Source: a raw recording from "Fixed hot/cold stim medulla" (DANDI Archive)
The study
The authors image neurons in live larval zebrafish by two-photon microscopy while the water flowing past is warmed and cooled, asking how medulla neurons represent hot and cold.

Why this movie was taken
It is one of many planes recorded one after another, each during its own run of the same roughly 18 min sequence; not chosen for what it shows. Fish 91, 6 days post fertilisation, nac -/-, Elavl3-H2B:GCaMP6s; plane index 11, aimed at the medulla (hindbrain), possibly including neighbouring regions. Each small spot is a neuronal nucleus, brighter when its neuron is active. One grey panel, 0-1068 s, 171 frames, each a 6.3 s average of 15 raw frames, so fast events are blurred; 0.893 µm per pixel. Approximate temperatures: 24.6 °C to 31 s; cooling to 19.9 by 82 s; stepped warming to 32.4 by 225 s; near 31.9 to 310 s; cooling to 19.6 by 419 s; 18.5 by 501 s; warming to 24.2 by 548 s and 30.8 by 666 s; cooling from 737 s, to 19.0 by 928 s; warming from 972 s to 27.3 by 1013 s; 25.4 at 1054 s; 27.9 at 1068 s. No motion or bleaching correction; focus may drift; fixed contrast; orientation uncertain.

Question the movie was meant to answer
Does the fluorescence of nuclei in this plane change with water temperature, and if so, which ones, where and when?

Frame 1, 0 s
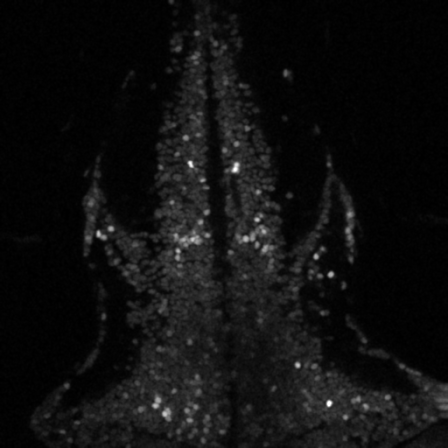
This is the hindbrain of a live larval zebrafish, its neurons packed into two halves along a dark midline. The tissue narrows toward what is probably the spinal cord and broadens toward the front of the hindbrain, perhaps reaching the cerebellum. The cell groups flanking it may be cranial ganglia or lateral hindbrain nuclei.

In other larval zebrafish work, trigeminal sensory neurons detect skin heating and cooling and pass the signal to the medulla, where neurons encode temperature level or its rate of change and help drive swimming. Firing lets calcium into the cell and on into the nucleus, where H2B:GCaMP6s brightens and then fades over seconds, so it reports smoothed activity. The coming warming and cooling will test which neurons prefer heat, cold or change.

At about 24.6 °C, before any stimulus, most nuclei are dim, as expected of cells firing little. A minority are bright: a roughly mirror-symmetric transverse band across both halves, a pair beside the midline nearer the narrow end, and scattered cells laterally and in the broad region. The symmetry suggests matched bilateral cell groups, perhaps tonically active, but one frame cannot separate activity from strong expression. Because warmth itself tends to dim GCaMP, uniform changes will need caution.

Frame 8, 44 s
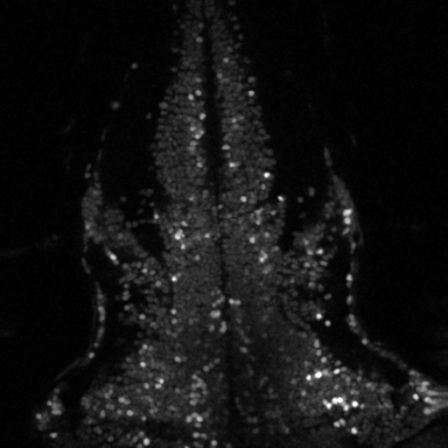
The biggest change here is probably a shift in which neurons are being sampled, not a temperature response. The focal plane moves through the hindbrain, so the transverse band thins out, different nuclei appear near the midline, and gaps open between the medulla and the lateral cell groups. Most of this happens by 25-31 s, while the water is still near 24.6 °C, so cooling cannot be the cause. The 0 s frame is therefore a poor baseline for individual cells, and the band's fading does not show that its neurons fell silent.

In the broad region, a cluster of nuclei on one side is already bright at 25 s. Some of its cells brighten further from 31 to 44 s, when the plane is steadier and the water has cooled by perhaps 1 °C. A few paramedian nuclei also gain signal. These could be early cold-responsive or spontaneously active neurons, but residual drift remains possible. Most medullary nuclei stay dim, so no widespread cold response is evident yet.

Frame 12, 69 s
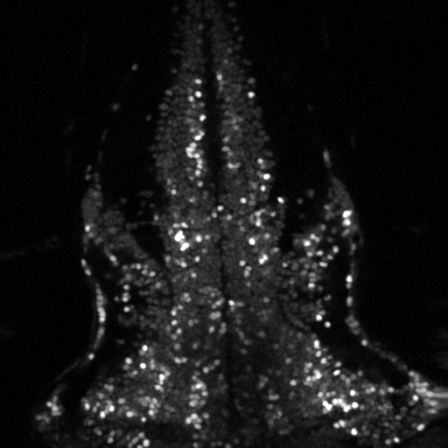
Cooling now coincides with broad recruitment of hindbrain neurons. As the water falls toward roughly 21 °C, H2B:GCaMP6s climbs over successive frames in many nuclei in both halves of the broad region, in the lateral cell groups, and in a paramedian column of the medulla that is stronger on one side and rises most from 57 to 69 s. The gradual rise fits sustained firing with calcium building up in nuclei, though slow reporter kinetics would also smooth brief bursts.

Many neighbouring medullary nuclei stay dim, so a general effect of cold on GCaMP brightness cannot easily explain the pattern. Sampling explains little either: from 44 to 69 s the tissue holds almost still and the same nuclei can be followed as they brighten in place.

This strengthens the earlier suggestion of cold-responsive neurons. Whether they encode cold level, cooling rate or evoked swimming cannot be separated while the temperature is still falling.

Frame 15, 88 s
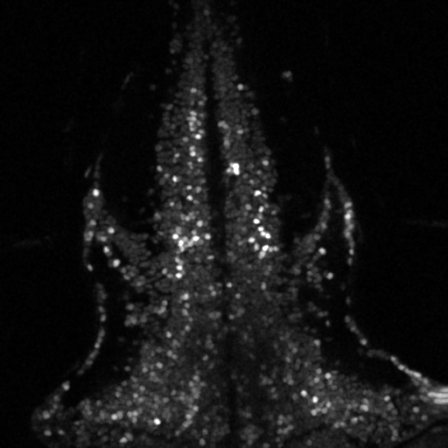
Cold-associated activity holds to the end of cooling, but the sampled depth then changes, so the fading that follows cannot be read as neurons switching off. From 69 to 75 s the same nuclei stay bright or brighten further, the one-sided paramedian column included, and a few paramedian cells opposite gain signal. This supports sustained activity in the cold rather than a brief burst.

From 82 s, as the water reaches its minimum near 19.9 °C and turns to warming, the plane moves through the tissue with hardly any sideways displacement: by 88 s the midline gap is wider in the medulla and the lateral cell groups have changed outline. Broad-region nuclei dim as warming begins, which could be relief from cold, yet many are probably different cells. Swimming, or expansion of the preparation as the temperature turns, could cause such a change.

Two groups flanking the midline in mid-medulla stay bright through the shift, so active cells probably extend through depth there. A compact cluster near the midline also brightens on the side opposite the column, but whether those cells were recruited or moved into focus is unclear.

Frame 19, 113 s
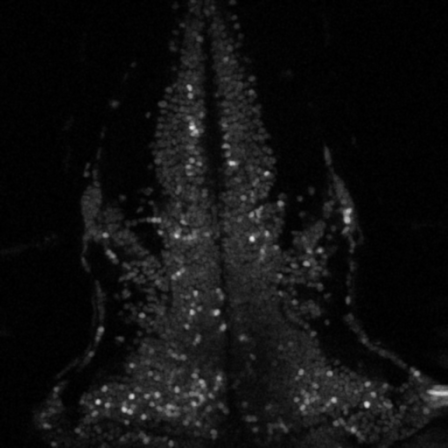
Many cold-recruited neurons now appear to quiet as the water leaves its minimum and begins stepped warming. Between 88 and 94 s, the two mid-medullary groups keep recognisably the same arrangement of nuclei while most of them dim, and they fade further by 101 s. This is better evidence of declining activity than the earlier dimming during the shift. Fading over 6-13 s fits nuclear calcium clearing after firing falls, smoothed by slow GCaMP6s. The compact cluster beside the midline stays bright to 101 s, so a uniform thermal loss of brightness is not the whole explanation. Slow drift in depth probably adds to the fading.

By 107-113 s that drift is clear: the medullary midline gap narrows and the lateral cell groups change outline. Paramedian nuclei farther forward, mostly on one side, emerge from 101 s and strengthen to 113 s, as do broad-region cells on that side. They may be early warming-responsive neurons or cells entering the plane; these frames cannot decide.

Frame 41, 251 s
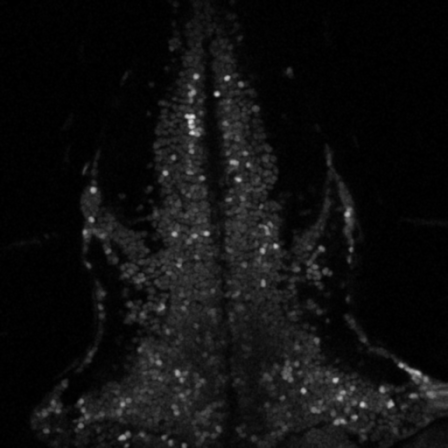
Warming leaves the hindbrain mostly quiet, but two brief, widespread episodes interrupt it, and a smaller set of neurons outlasts the second. By 207 s the tissue outline again resembles that at 113 s, yet many broad-region nuclei and the forward paramedian cells are dimmer. This weakens my earlier idea that those cells prefer warmth, at least as a sustained level. Thermal dimming of GCaMP may contribute.

At 157 s, as the water warms through roughly 28 °C, the tissue is smeared lengthwise, probably by a vigorous swim attempt. At 163 s many nuclei look bright in both medullary halves, and by 170 s they have gone, as expected of a motor burst, though blur and a changed depth make their brightness unreliable.

The tissue jumps again at 214 s, near 31 °C. Bright nuclei fill both paramedian columns by 220-226 s and again at 239 s, near 32 °C, including a mid-medullary cluster, and most are dim by 245-251 s although the water stays hot. The plane moves at both ends of this episode, so neither onset nor decline is clean, but adaptation or responses to warming or movement are likely. A short row of caudal paramedian nuclei on one side remains bright, making them candidates for heat responses.

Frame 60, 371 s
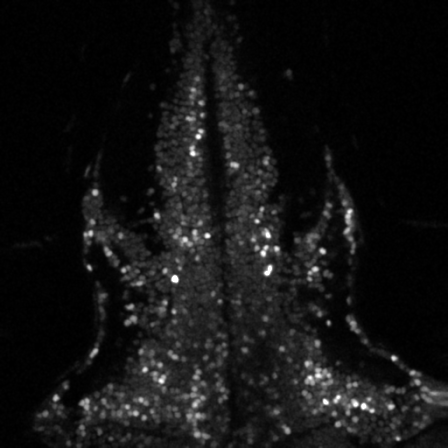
Cooling now recruits many hindbrain neurons while the water is still warm, which points to sensitivity to falling temperature rather than cold alone. On the hot plateau, activity stays sparse through 314 s, although two mid-medullary nuclei on one side and a cell just ahead of them brighten briefly around 264 s, near 32 °C. Once cooling begins, nuclei on both sides of the mid-medulla brighten strongly by 352 s and more by 371 s, along with the lateral cell groups and both halves of the broad region. Several were already faintly visible in the same places, and the tissue outline is steadier than before, so focus drift explains less.

By interpolation, the water is near 27 °C at 352 s and 25 °C at 371 s, about where it started, when the resting fish was quieter. Relief from heat or adaptation to it could also contribute. Cooling may lift GCaMP brightness generally, but many dim neighbours argue for selective firing.

The caudal paramedian row stays bright until about 314 s and fades by 333 s, strengthening its case as heat-responsive. By 371 s, other nuclei nearby are bright, perhaps an intermingled cooling-responsive group.

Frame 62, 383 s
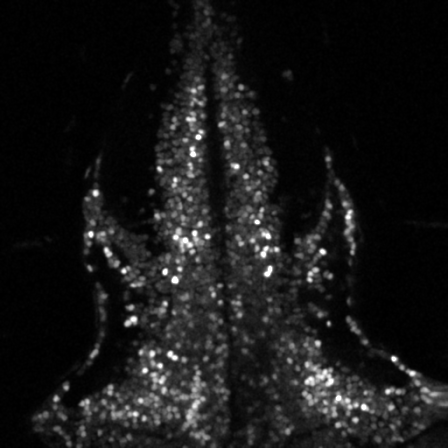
Recruitment spreads well beyond the first cooling-responsive cells as the water falls through roughly 24 °C, just below its starting temperature. The mid-medullary groups on both sides stay bright, while many previously dim neighbours join them through 377 and 383 s: nuclei along both medullary halves, small pairs flanking the midline farther forward, and clusters in the broad region. One lateral nucleus beside an already bright cell climbs in both steps. The tissue outline barely moves, so most of these look like the same cells gaining nuclear calcium, although slight depth drift remains possible.

The staggered onsets suggest that neurons have different thresholds, or that some integrate the cooling for longer; swim-related input could also add recruits. Since even weakly labelled nuclei brighten, some of the gain may be cold raising GCaMP brightness, but a few bright broad-region nuclei on one side dim meanwhile, so the change is not uniform. Those cells may respond only transiently to cooling, or have left focus.

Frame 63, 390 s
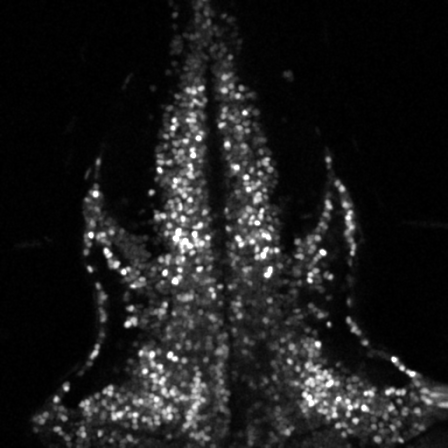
Much of the medulla now activates almost together. In one 6 s step, as the water passes roughly 23 °C, dozens of previously dim or moderate nuclei brighten in both halves, from the mid-medullary groups well toward the caudal end. The midline gap and tissue outline stay put, and the same nuclei can be matched between frames, so this is mostly nuclear calcium rising rather than new cells entering the plane.

The lateral cell groups and most of the broad region, already active, change far less, and a dim lateral patch stays dim. With under 1 °C of further cooling, such a regional jump weakens my suggestion that cold-enhanced GCaMP brightness explains the spread.

Earlier recruitment was staggered, but this near-synchronous step points to a shared input. Cooling signals may have crossed a network threshold, or the fish may have attempted to swim, engaging reticulospinal and other premotor neurons. No smear marks a movement here, though averaging could hide a brief one. Whether the activity persists as cooling continues should help separate these.

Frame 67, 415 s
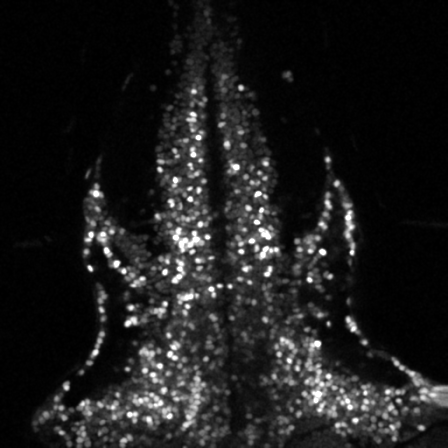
The burst of medullary activity outlasts its onset but not the cooling. Nuclei in both halves stay bright, some brighter still, through 402 s. Many caudal neurons then dim by 408-415 s, although the water keeps falling toward about 20 °C. Landmark nuclei among them hold their places and brightness, so much of the fading is probably calcium clearing after a shared transient drive, as from a swim attempt, or adaptation. Neither cold level nor steady cooling alone explains it, and cold-enhanced GCaMP brightness would predict the opposite.

The mid-medullary groups persist, which makes them better candidates for sustained cooling or cold responses. Just forward of them, a few nuclei flanking the midline and a short transverse cluster on one side brighten progressively, probably later recruits at colder temperatures.

In the broad region, the medial edge brightens on one side while a paramedian strip fades on the other. Nuclear patterns change there, so slow depth drift probably contributes.

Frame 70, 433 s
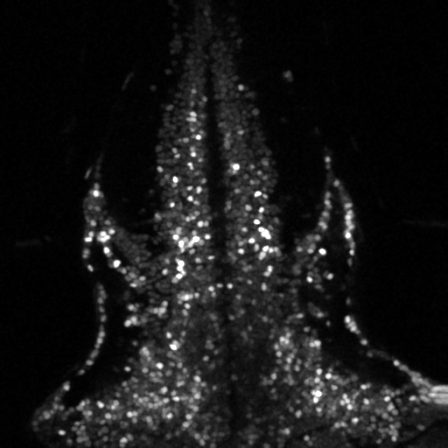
Many neurons quiet as the rapid cooling ends, although the water remains cold. After about 419 s the cooling slows more than eightfold, and nuclear calcium then falls stepwise through 433 s in much of the medulla, lateral cell groups and broad region. Medullary nuclei mostly hold their positions, so the loss there fits neurons driven by cooling rate, or adapting to cold. Clearance from the earlier shared burst probably contributes, especially in caudal cells already fading before the rate changed.

The mid-medullary groups on both sides stay bright, as does a small column of nuclei just forward of one of them, making them candidates for cold-level neurons. The column lies where nuclei also flickered on around 264 s in hot water, so any preference for cold would be partial. Slow nuclear calcium clearance could still prolong their signal, so the coming cold plateau is the better test. The short transverse cluster dims, so my suggestion that it was recruited by colder temperature now looks weaker.

In the broad region, the paramedian strip on one side breaks up and its nuclear pattern changes, so depth drift probably adds to the dimming there.

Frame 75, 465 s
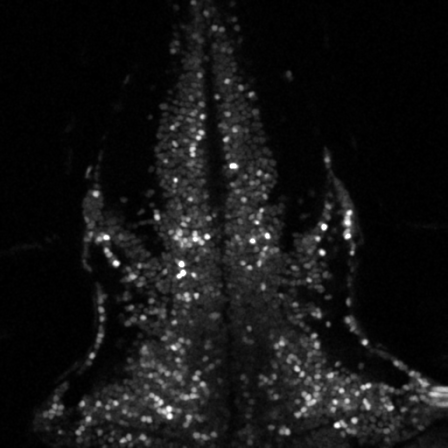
The hindbrain keeps quieting on the cold plateau, leaving a smaller set of active neurons. Through 446 s, in a nearly steady plane, many medullary and broad-region nuclei dim gradually while the water cools only slowly, near 19 °C. This fits firing that followed the cooling rate or adapted to cold, with nuclear calcium clearing.

Between 446 and 452 s the sampled depth changes: caudal nuclei appear on both sides, the lateral cell groups alter outline, and midline-flanking nuclei vanish. These are not reliable onsets or silencings. Two roughly matching paramedian clusters, one in each half of the broad region, brighten at 452 s, more strongly on one side, and decline only partly by 465 s in a steadier plane. With the temperature almost flat, this is more likely a bilateral burst of other origin, perhaps tied to a swim attempt that also moved the tissue, than a thermal response.

The small column forward of one mid-medullary group stays bright across the shift, over 40 s after rapid cooling ended, so slow clearance alone is unlikely; cold level probably helps to hold it on. The opposite mid-medullary group thins and dims, weakening its case, though the depth change contributes.

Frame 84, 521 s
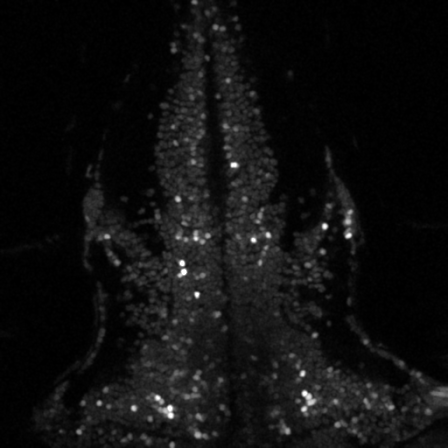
Warming now quiets much of what the cold left active. Through 490 s, on the cold plateau, most nuclei dim only slowly. Once warming starts near 501 s, the lateral cell groups, caudal medulla and many broad-region nuclei fade much faster, by 515-521 s at roughly 20-21 °C. Nuclei largely hold their places, so depth drift explains little. Relief from cold is the likely cause, though thermal dimming of GCaMP and slow calcium clearance probably contribute.

The paired paramedian clusters of the broad region do the opposite: both are brightening again by 496-503 s and stay bright through 521 s, the weaker side rising most between 503 and 515 s. Their climb begins around 490-496 s, before the water warms, and the same cells were bright at 452-465 s on the cold plateau. Warming therefore cannot have started it, though it may prolong it; intermittent bilateral bursts, perhaps linked to motor activity, fit better.

The small column forward of one mid-medullary group stays bright, and a nucleus just ahead of it brightens by 484 s, during the plateau. These fit a cold-dependent drive, but they must still fall with further warming. The opposite mid-medullary group has retained several bright nuclei through the plateau, so I discounted it too soon.

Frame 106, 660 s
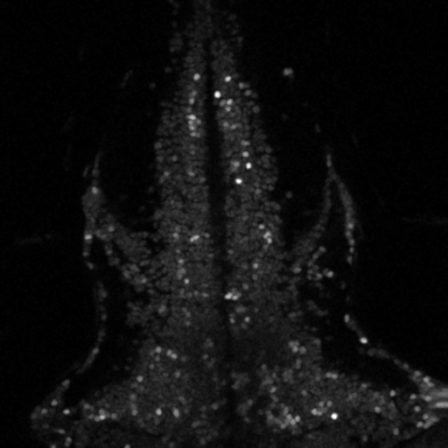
The hindbrain reaches a quiet baseline by about 530-540 s, as the water returns toward 23 °C, and stays sparsely active on a plateau near 24.7 °C; a caudal medullary population is then bright as the water warms again. The sampled depth changes by 547 s, but around 616-635 s the tissue again resembles 521 s. By then, at about 25-26 °C, the small column forward of one mid-medullary group is no longer conspicuous. This fits activity favoured by cold, though imperfect depth matching could contribute. In the opposite group, what looks like the same nucleus is still bright at 616 s, with the water back at its starting temperature, and dims by 635 s, so cold alone does not explain its activity.

Between 565 and 591 s, in a nearly constant plane, a bright medullary pair beside the midline fades while two adjacent lateral nuclei brighten. The water is almost steady then, so these are probably spontaneous or slowly adapting changes rather than responses to warming. The lateral pair fades by 635 s.

At 653 s, as the water passes roughly 29 °C, the tissue blurs and jumps, probably a swim attempt. By 660 s, near 30 °C, caudal paramedian nuclei are bright in both halves, recalling the earlier heat-associated row. The plane has shifted strongly, so their onset cannot be timed; persistence on the hot plateau would strengthen the case.

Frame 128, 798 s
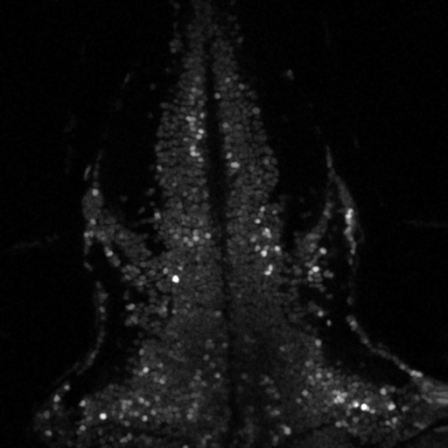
Cooling again recruits hindbrain neurons while the water is still warm, repeating the response seen at 352 s. On the hot plateau the medulla is otherwise sparse. The depth shifts between 685 and 704 s, toward the plane of the first hot plateau, and there the caudal paramedian row is visible again at 697-710 s, then gone by 722 s though the plane is steady and the water still near 31 °C. This repeats its association with heat but argues against sustained heat coding.

The small column forward of one mid-medullary group, a candidate for cold-level coding, is also bright in hot water: two of its nuclei from 685 s, peaking with the cell ahead of them at 722 s, and dim by 741 s. Opposite, two mid-medullary nuclei are bright by 729 s, before cooling. Some mid-medullary activity therefore has a cause other than cold.

From 754 to 798 s the plane is steadier. A caudal paramedian column, mainly on one side, brightens by 773 s, followed by more mid-medullary nuclei and lateral cells by 798 s, near 27 °C. This cooling is about 60% as fast as the earlier one, so even moderate cooling, or relief from heat, appears sufficient. The caudal column supports an intermingled cooling-responsive group there. A lateral broad-region cluster, conspicuous from about 700 s, stays bright across plateau and cooling; it may be tonically active, and its onset coincides with the depth shift.

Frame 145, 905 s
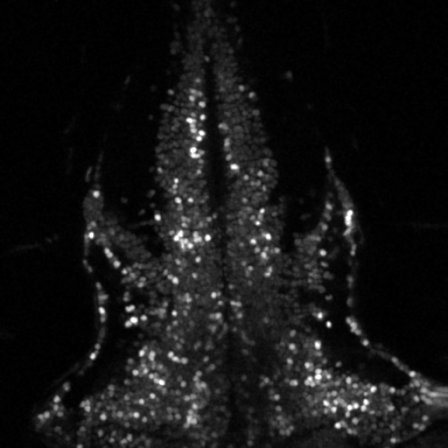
The hindbrain's response comes in two phases that follow the rate of cooling: an early, limited one that partly lapses when cooling nearly stalls, then strong recruitment when cooling resumes. From about 813 to 870 s the water only drifts from 25.8 to 24.4 °C, roughly a third as fast as before. Broad-region nuclei recruited earlier lose about half their brightness between 798 and 848 s, including the lateral cluster I called possibly tonic, and the caudal column weakens. Mid-medullary groups hold out longer: a pair there brightens into the stall and dims only from about 840 s. Slow drift in depth by 854 s adds to that loss, so it is not a clean silencing.

From 867 to 905 s cooling quickens again, from about 24.4 to 21.2 °C, and nuclear calcium climbs in the caudal column, both mid-medullary groups, midline-flanking pairs, lateral cell groups and broad region. Lapse during the stall and return with faster cooling fit neurons sensitive to falling temperature, adapting when it steadies. Colder water may still add to the second rise, which is much the larger although this cooling is only modestly faster than the first. One bright mid-medullary nucleus dims by 905 s while its neighbours brighten, so cold-enhanced GCaMP brightness is not the whole explanation.

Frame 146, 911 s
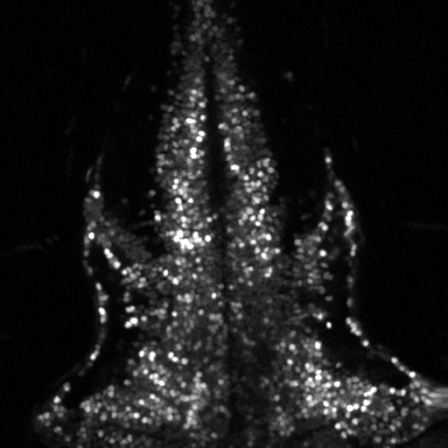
The medulla again activates almost together, repeating the near-synchronous step at 390 s. Within one 6 s step, nuclear calcium rises in dozens of previously dim neurons along both halves, from the mid-medullary groups to the narrow caudal end. One lateral cell group and parts of the broad region gain less strongly. The caudal column and mid-medullary nuclei hold their positions, so drift cannot explain most of this.

The water is near 20.6 °C by interpolation, against roughly 23 °C at the first event, and it has cooled by only about 0.6 °C in this step. The very first cooling reached 19.9 °C without any such step. A fixed temperature threshold therefore fits poorly. More likely, sustained cooling drives build up until a shared command fires, probably a swim attempt engaging premotor and reticulospinal neurons, or spontaneous swimming happens to coincide; no movement smear shows this directly. Recruitment remains selective: a patch beside the midline in one caudal half and a lateral patch on the opposite side stay dim, so cold-enhanced GCaMP brightness is not the main cause.

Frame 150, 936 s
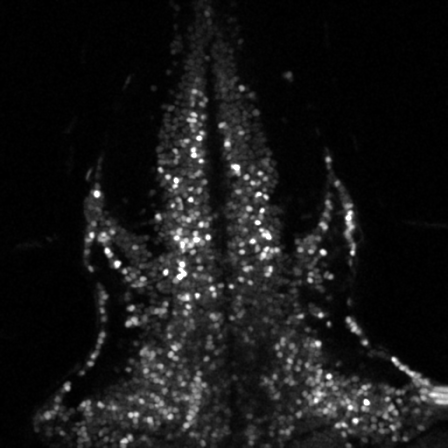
The shared medullary burst fades while a more restricted set of neurons stays active in the cold. Nuclei in both halves remain bright through 924 s, then most caudal cells and much of the broad region dim by 930-936 s. Cooling stops near 928 s at about 19 °C, so loss of a cooling-rate drive fits. But the first burst also faded within roughly 20 s while cooling continued, so clearance after a transient shared drive, perhaps a swim attempt, fits as well. The water is still cold, so neither cold level nor temperature-dependent GCaMP brightness explains the fall. Slight depth drift probably adds to it in the broad region and lateral groups, where nuclear patterns change.

The one-sided caudal column and both mid-medullary groups partly persist. A small cluster just forward of one group brightens between 917 and 924 s and stays bright at 936 s, as its neighbours fade. It lies where the column that lasted through the earlier cold plateau did, so it is probably the same population, recruited again and much more strongly than in its brief activity in hot water.

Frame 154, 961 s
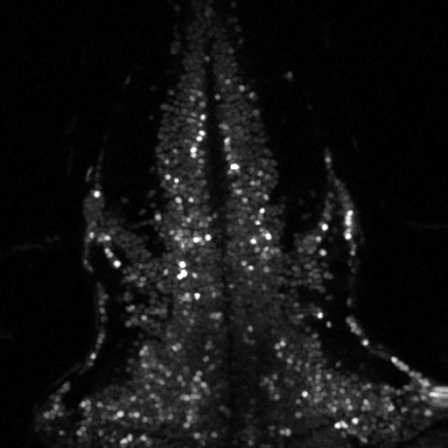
The hindbrain settles toward a sparse active set while the water holds near 19 °C, much as it did on the previous cold plateau. From 936 to 961 s, nuclear calcium falls gradually in most medullary, lateral and broad-region neurons. With rapid cooling over and warming not yet begun, this fits loss of a cooling-rate drive, adaptation to cold, and slow clearance after the shared burst. Landmark nuclei hold their places, so drift explains little in the medulla, though it may contribute where the broad-region paramedian strip breaks up.

The compact cluster forward of one mid-medullary group barely dims, over 30 s after cooling stopped, and a nucleus just ahead of it also stays bright. This repeats the earlier plateau and fits strong, sustained drive by cold. Since the same cells were also briefly bright in hot water, cold cannot be their only input; the coming warming should test how far they depend on it. A few nuclei bordering the midline caudally and in both mid-medullary groups also persist.

One broad-region nucleus brightens from 949 s against the trend, perhaps spontaneously or by entering focus. It sits in one of the paired clusters that lit up during the previous cold plateau.

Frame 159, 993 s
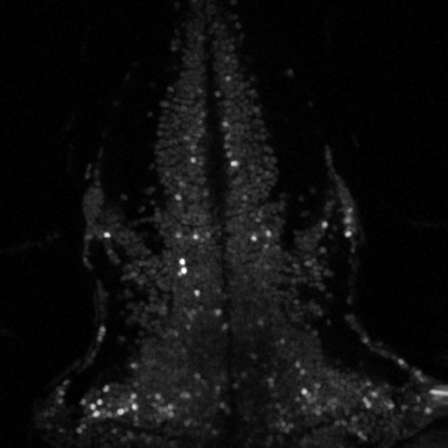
Warming quiets most cold-active neurons within about 20 s. From 961 to 974 s, while the water is still below 19 °C, nuclear calcium changes little in most cells. It then drops steeply through 980, 986 and 993 s in the medulla, lateral groups and much of the broad region, as the water passes roughly 19 to 22 °C. The caudal column nearly vanishes while landmark nuclei hold their places, so relief from cold or a warming-driven inhibition is likely, with thermal dimming and slight depth drift contributing.

The compact cluster forward of one mid-medullary group outlasts its neighbours: two nuclei stay bright, while a third and the nucleus ahead of them dim. These cells may have a higher switch-off temperature or slower calcium clearance, so warmer water must still test them.

The paired paramedian clusters of the broad region brighten together again at 967-980 s, beginning before the water has warmed, and fade by 993 s. This matches their earlier bursts and argues against a response to warming itself. Farther laterally, a different group on one side rises only from 980-986 s, and by 993 s several of its nuclei are bright. Some of these cells also brightened early in the previous warming, so they are better candidates for warming-responsive neurons, although drift in depth accompanies both warmings.

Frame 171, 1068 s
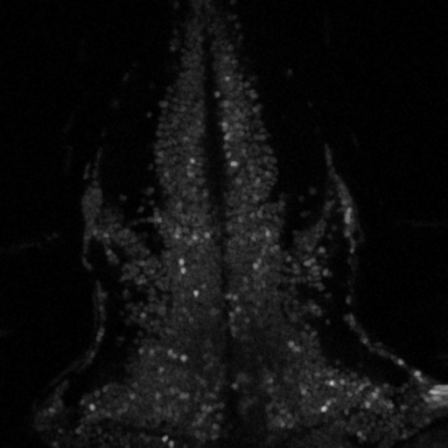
Warming through about 25 °C probably triggers a vigorous swim attempt, which smears the medulla lengthwise at 1005 s and leaves the hindbrain at another depth. Many nuclei look bright in both halves then, as expected if motor circuits fired, but blur and mixed depths make their calcium unreliable. The sparser pattern at 1018 s therefore does not prove silencing.

A short row of nuclei in one lateral cell group is brighter by 1030-1043 s, and a cluster in one half of the broad region rises steeply from 1037 to 1049 s, as the water slips from about 27.5 toward 25.8 °C. Both could be responses to mild cooling, though the tissue is still resettling. The broad-region cluster has gone by 1062 s, when the plane has moved again and warming has resumed.

By 1055 s the earlier plane is partly regained, and more so by 1062 s. In the compact cluster forward of one mid-medullary group, one nucleus and the cell ahead of it are bright again at about 25.5 °C, so they are not active only in deep cold. They dim by 1068 s at 27.9 °C, as do many broad-region nuclei. That fits suppression by warmth or sensitivity to cooling, but renewed depth change and thermal dimming remain, and the cluster's earlier activity in hot water argues against simple cold-level coding.

